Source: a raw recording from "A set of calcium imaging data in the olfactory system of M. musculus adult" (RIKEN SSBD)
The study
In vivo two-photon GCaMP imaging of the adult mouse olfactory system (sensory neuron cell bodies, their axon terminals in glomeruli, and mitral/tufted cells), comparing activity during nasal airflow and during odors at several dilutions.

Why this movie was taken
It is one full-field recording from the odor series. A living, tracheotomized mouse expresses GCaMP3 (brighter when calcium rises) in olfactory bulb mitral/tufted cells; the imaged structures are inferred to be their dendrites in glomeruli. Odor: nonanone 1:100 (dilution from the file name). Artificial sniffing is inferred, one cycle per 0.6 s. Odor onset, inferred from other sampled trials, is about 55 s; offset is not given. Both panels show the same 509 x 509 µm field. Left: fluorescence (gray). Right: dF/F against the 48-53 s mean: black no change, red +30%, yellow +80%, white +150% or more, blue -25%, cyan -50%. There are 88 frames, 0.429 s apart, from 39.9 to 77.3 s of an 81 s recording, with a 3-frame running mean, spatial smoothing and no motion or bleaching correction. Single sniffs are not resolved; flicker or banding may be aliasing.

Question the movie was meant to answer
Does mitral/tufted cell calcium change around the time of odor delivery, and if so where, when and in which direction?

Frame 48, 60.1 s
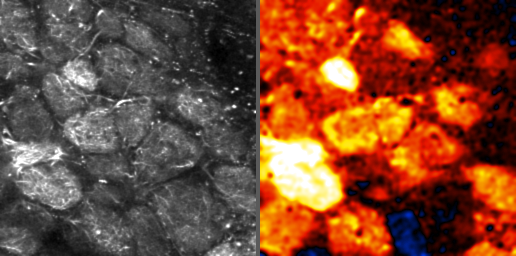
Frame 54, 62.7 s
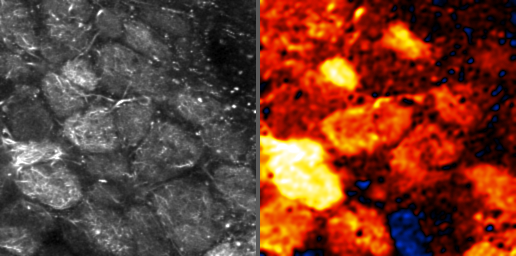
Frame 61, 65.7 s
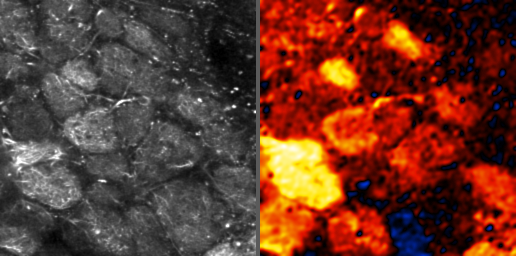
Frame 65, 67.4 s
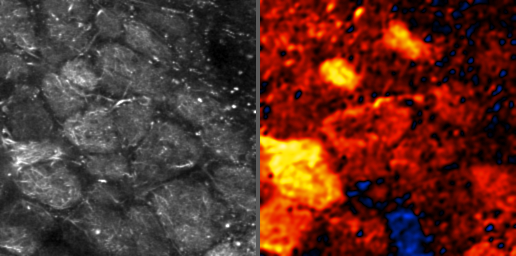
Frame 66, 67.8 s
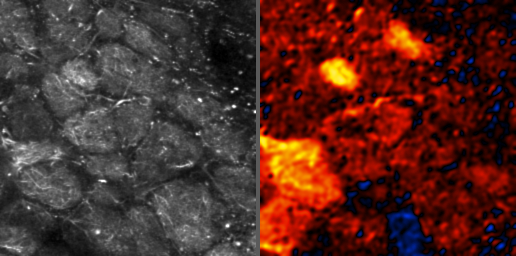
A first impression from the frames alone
Slowly recruited glomerulus re-intensifies as the odor drive collapses, then outlasts the movie. Its tufts do little in the first second of the response, rise over about 2-4 s to a plateau near +65%, and sag by 68.3 s. They climb again to about +65% (core near +90%) at 69.6 s, when most other responders are already near or below reference, and still sit near +20% at 77.3 s. A renewed rise cannot be slow GCaMP3 or calcium clearance. It needs new input or local regenerative activity at odor offset. Possible causes are low-affinity or slowly cleared ligand at this receptor, relief from inhibition by glomeruli that have just fallen silent, or sustained external tufted excitation. Slow rise and persistence recur in other trials according to the earlier notes; the second peak is less certain.

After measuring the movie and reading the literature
Slow glomerulus brightens again after the odor ends
In all three repeats, one small cluster of mouse smell-relay dendrites turned on slowly and stayed bright for many seconds after its neighbours had gone quiet; a clear second brightening about two seconds after those neighbours collapsed was seen in only one of the three.

The tests that would settle the cause cannot be run here: there are no stimulus traces, no sensory-terminal recording and no trial without odor. The one timing test available did not establish that the second brightening is tied to odor offset. In the two repeats not used to pick the time, agreement with 69 s was no better than chance allows (p = 0.10-0.23).

What is seen is solid. The slender glomerulus above the upper-central one reaches half its plateau at about 58-59 s in 3 of 3 trials, while clearly excited neighbours reach half-peak by 55.8-56.7 s. After the strong lower-left glomerulus collapses, half gone by 67.8 s, this one stays bright until about 74-75 s and is still raised when the movies end. It has the largest signal at 72-74 s among the regions listed, though a small bright glomerulus also ends above baseline.

In 1 of 3 trials, the main movie, it clearly brightens again, from +0.68 at 68.3 s to +0.94 at 69.6 s in gray-panel units, against baseline noise of 0.03 and the biggest such rise among 15 regions (0.27 against 0.12). The rise covers the whole glomerulus, dim and bright parts alike. Registration shows no jump, no fibre enters focus and the surround does not explain it. The running mean blurs its timing but cannot make a rise out of a steady fall. It is calcium activity.

The other two trials have only small maxima, at 69.1 and 69.5 s, of 0.14 and 0.11, smaller than the swings on their own plateaus (0.20 each). Further bumps occur at other times. The reader is right that slow clearance cannot produce a renewed rise, but the step to 'new input at odor offset' is not shown. A chance fluctuation in a persistently driven glomerulus is somewhat more likely than a rebound. Rebound remains possible: two other regions rise near 68 s in the main movie and trial 8, one after suppression, but they peak about a second earlier.

The best account is slow excitation that outlasts the odor, with real fluctuations on top. Lingering ligand, external tufted cells and altered inhibition are untested causes. The claim covers one glomerulus, one odor, three trials.

The nearest opened paper, on glutamate reaching these tufts, already reports slow facilitating rises and slow returns after offset. ON-plus-OFF glomeruli were 28 of 500 measurements in another. Only the combination, with a re-peak clear once, was not found in the passages read. The source paper could not be opened.

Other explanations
1. OFF rebound or release from inhibition at odor end. For: weak maxima at 69.1-69.5 s in the two other trials; lower-right (suppressed at onset, peak about +0.19) and lower-central (+0.38, +0.59) rise after offset in the main movie and trial 8. Against: those peak about 1.2 s earlier, at 68.3 s; timing not significant in the two independent trials. About 35%.
2. Chance fluctuation of sustained activity. For: plateau rises of 0.20 in trials 8 and 9; other bumps at 71.3 s (trial 8), 70.8 s (trial 9, ring-subtracted), 74.3 s (main); plateau fluctuation correlations inconsistent (0.20, 0.66, 0.01). Against: offset-window correlations all positive (0.26, 0.56, 0.81; only 12 smoothed points), and in the main movie the bump (0.27) exceeds that trial's plateau rises (0.08). About 55%.
3. Airflow change or a second odor wave at valve switching, at the receptor. No stimulus record to test it. About 10%.
4. Motion or a bright process entering focus: checks speak against it; pure axial motion is only indirectly tested. Below 3%.
5. Neuropil or scattered light: the surround falls smoothly and subtraction does not remove the bump. Below 2%.
6. Sniff aliasing: expected period about 1.5 s (my arithmetic), should show in other glomeruli. Below 3%.
7. Slow GCaMP3 clearance: cannot make a renewed rise. Rejected for the bump.

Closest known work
NEAREST: PMC8059884 (opened): glutamate onto mitral/tufted tufts shows reproducible, glomerulus-specific slow 'facilitating' rises and prolonged increases returning slowly to baseline after offset, with highly correlated postsynaptic calcium; external tufted excitation is offered as a cause. Same: slow onset and prolonged decay, which covers the 3/3 part of this finding. Differs: 2-s presentations in the passage seen; no re-peak described.
PMC8474650 (opened): two-photon mitral/tufted glomerular output; 28/500 glomerular measurements ON and OFF, not seen in sensory input. Same: added offset component. Differs: passages describe no slow plateau that re-peaks and persists.
PMC4219419 (opened): mitral cells with slow rise/slow decay, persistent increases, occasional OFF; none in almost 1000 external-tufted-cell/odor pairs.
PMC3578271 (opened): OFF and post-inhibition rebound in juxtaglomerular cells; 2% of responding glomerular regions OFF.
PMC3610170 (opened): apparent offset responses in awake mice with sniff bursts; less likely here if sniffing was artificial.
PMC3761593 (odor afterimage, cited): could not be opened, a lead only.
LEFT AS NEW: only the combination, in one glomerulus, of a slow outlasting response with a re-peak about 2 s after its neighbours collapse, and that re-peak is clear in 1 of 3 trials.

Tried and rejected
Rigid registration (traces barely changed); ring subtraction (bump remains); tile and 15-ROI comparisons; ROI split by half and brightness; sharpness and static correlation as focus proxies (no step at the bump). Circular-shift timing test: all three trials p = 0.018-0.064, trials 8 and 9 alone p = 0.10-0.23, so locking is not established. Processing: the 3-frame running mean (about 1.3 s) blurs times and smooths amplitudes, and cannot turn a steadily falling signal into a rise; it could turn a brief event or noise into a smooth bump, but baseline SD after the same averaging is 0.03. The excerpt ends at 77.3 s, so the full return was not seen. The dF/F offset was not subtracted and the gray panel appears clipped, so amplitudes are scale-dependent; timing is not. Deconvolution and kinetic fits were not attempted.

